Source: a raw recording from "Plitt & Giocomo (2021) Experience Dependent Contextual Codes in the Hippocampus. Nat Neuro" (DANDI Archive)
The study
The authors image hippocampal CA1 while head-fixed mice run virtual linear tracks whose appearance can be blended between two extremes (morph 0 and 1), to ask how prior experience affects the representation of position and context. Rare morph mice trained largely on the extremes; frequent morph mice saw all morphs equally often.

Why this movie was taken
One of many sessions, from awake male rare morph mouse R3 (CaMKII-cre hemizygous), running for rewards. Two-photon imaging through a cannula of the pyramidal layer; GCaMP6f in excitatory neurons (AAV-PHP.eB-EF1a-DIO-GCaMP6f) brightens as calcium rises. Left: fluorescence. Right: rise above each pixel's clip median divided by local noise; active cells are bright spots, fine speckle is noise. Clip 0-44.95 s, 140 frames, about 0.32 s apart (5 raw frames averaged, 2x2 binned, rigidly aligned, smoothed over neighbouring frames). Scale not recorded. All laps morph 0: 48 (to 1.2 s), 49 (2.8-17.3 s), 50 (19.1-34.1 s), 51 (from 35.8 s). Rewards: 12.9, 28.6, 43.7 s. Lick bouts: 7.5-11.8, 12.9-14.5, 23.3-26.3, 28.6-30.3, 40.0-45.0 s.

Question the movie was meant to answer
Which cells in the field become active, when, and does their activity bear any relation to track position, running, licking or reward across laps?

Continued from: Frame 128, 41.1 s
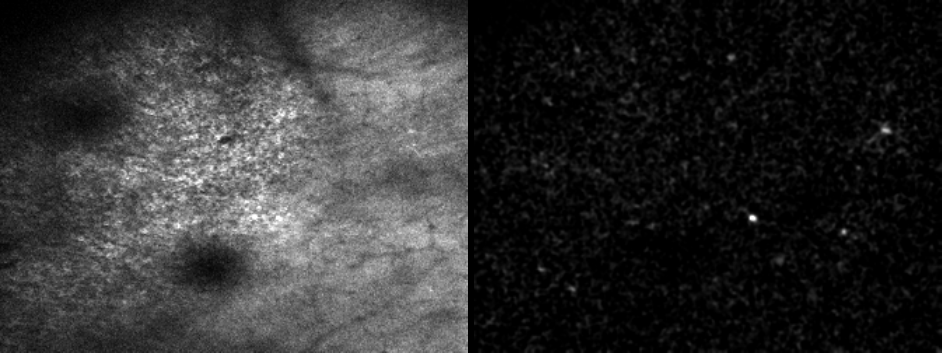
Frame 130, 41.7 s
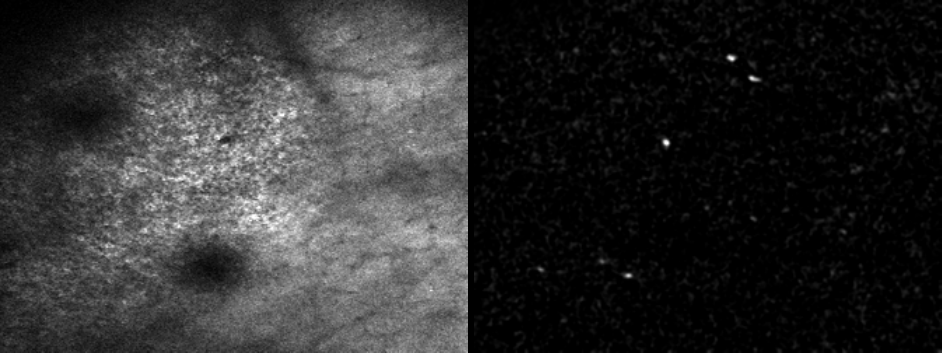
CA1 ends its lull while licking continues, as in lap 49, so steady licking again does not hold the network quiet. The neuropil-edge soma that dominated at 41.1 s dims by 41.4 s and is almost at baseline by 41.7 s, as expected if it fired a brief burst and its calcium is being cleared.

Its replacements start in overlapping steps. A soma at the margin of the patch away from the large vessel shadow, faint at 41.1 s, is strong by 41.4 s and holds. Three cells only faint at 41.4 s are strong by 41.7 s: an elongated neighbour of that soma, a mid-patch soma and one beside the large vessel shadow. They are widely spread, which suggests independently tuned cells rather than one local event. The mid-patch soma is the second member of lap 49's mid-patch pair, again following the first, though it now fires about 35 cm further on.

The diffuse neuropil spot fades as background speckle settles, which fits tissue movement without proving it.

Reward is still 2 s away, so it cannot drive this group. The mouse is running slowly, about 21 cm/s on average and slowing further, so renewed running is unlikely; position or anticipation could. Recovery near 235–240 cm is close to where activity returned on laps 49 and 50.

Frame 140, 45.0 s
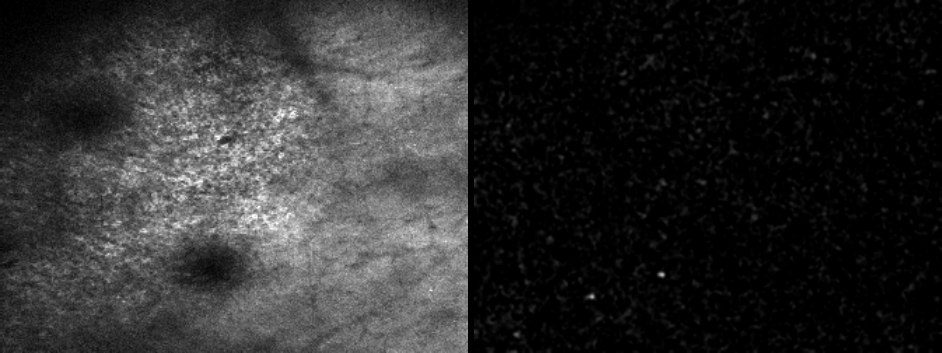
CA1 falls quiet about 1 s before the third reward, regains a few scattered cells around it, then thins again as licking continues. The patch and margin somata strong at 41.7 s dim by 42.4 s, when a neighbour of the vessel-shadow cell briefly takes over, and by 42.7 s only weak spots remain. The mouse is slowing almost to a stop, about 8 cm/s on average, so this quiet cannot be due to reward.

Two far-margin somata are active by 43.3 s, before reward (43.7 s), and still visible at 44.0 s. One of them fired on lap 49 at 9.4–11.6 s, peaking near 275 cm as it does now. Reward came at about 330 cm on that lap but at 282 cm on this one, so this cell follows place better than time to reward. It was silent there on lap 50.

At 44.0 s several more cells appear weakly, including one in the neuropil that fades by 44.3 s. Two somata near the vessel shadow last to 45.0 s, one weak at first. Reward could trigger these, but the dominant far-side cell of lap 50 does not fire again.

Quiet at the reward stop on all three laps fits loss of running, though the clip ends before any recovery here. Overall, activity follows lap stage and running more consistently than licking, and the most repeatable cells are those around the lap end, the gap and the lap start.

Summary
CA1 pyramidal cells turn input from CA3 and entorhinal cortex into spikes, and each burst lights GCaMP6f for about a second. At any moment only a few scattered cells were active, and the group turned over within about 1–3 s, as overlapping place fields would predict. Activity built up about 1 s into each lap, with about a dozen cells active at 37.2 s. Many of these cells returned: early in laps 49, 50 and 51, in the gaps between laps (1.3–3, 17.5–19.1 and 34.3–35.9 s) and at lap ends, the same somata fired in similar order. Mid-track, turnover continued (9.4–11.0 s), with lulls at 9.1, 22.6 and 40.4 s, but few cells repeated. Around the rewards, as the mouse stopped, activity thinned: no cell stood out at 15.2 s, one soma dominated at 29.1–30.4 s, and lap 51 was already quiet by 42.7 s, before its reward. After the first two stops, many cells came on as running resumed (16.2 and 31.4 s), and at 30.4–30.7 s three that had fired just before the stop lit up again.

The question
The movie answers much of this. Individual cells relate to lap stage. Between laps 49 and 50 the pattern of active cells correlates at about 0.5–0.7 over the first 120 cm and near zero beyond 180 cm; lap 51 agrees over the first 60 cm and less after that. One soma fired near 45 cm and another near 140–170 cm on all three laps. One far-margin soma fired near 275–280 cm on laps 49 and 51 although reward was at 330 and 282 cm, so it tracked place, not reward. Running matters too: speed averaged 3–8 cm/s around the stops, when cells were fewest, but lulls also came at a steady 24 cm/s. Licking is a poor explanation, because cells turn over within bouts and lick onset brings recruitment at 7.8–8.1 and 23.3–23.6 s but decline at 40.4 s. Reward cannot trigger the cells that precede it (12.6, 43.3 s); one soma at 29.1–30.7 s could respond to it or to the stop. Position and time since lap start remain hard to separate, because the laps were run at similar speeds and three laps are few.

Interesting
1. The field quietens when the mouse stops for reward, and some cells active before the stop resume after it. A second session from this mouse and one from another mouse also show fewest active cells around near-zero speed. I am fairly confident of the pattern. Loss of running is the likely cause, since place-cell rates rise with speed in other work [PMC6029848], but drinking overlaps it. Compare rewarded and unrewarded stops, and drinking while running.

2. The gap between laps has its own returning cells, firing while the mouse runs at about 60 cm/s. They could encode the gap, time since the lap ended or the coming start. The recurrence is clear, its meaning a guess. Vary gap length and check whether firing follows elapsed time, distance run or lap start.

3. Cells near the track start repeat from lap to lap, while those between about 180 cm and reward mostly do not. In related work, track-locked CA1 cells are densest at the track ends, whose edges seem to anchor them [PMC12229899]. With three laps, my confidence is moderate. Map cells over many laps and compare reliability along the track, with landmarks or reward moved.

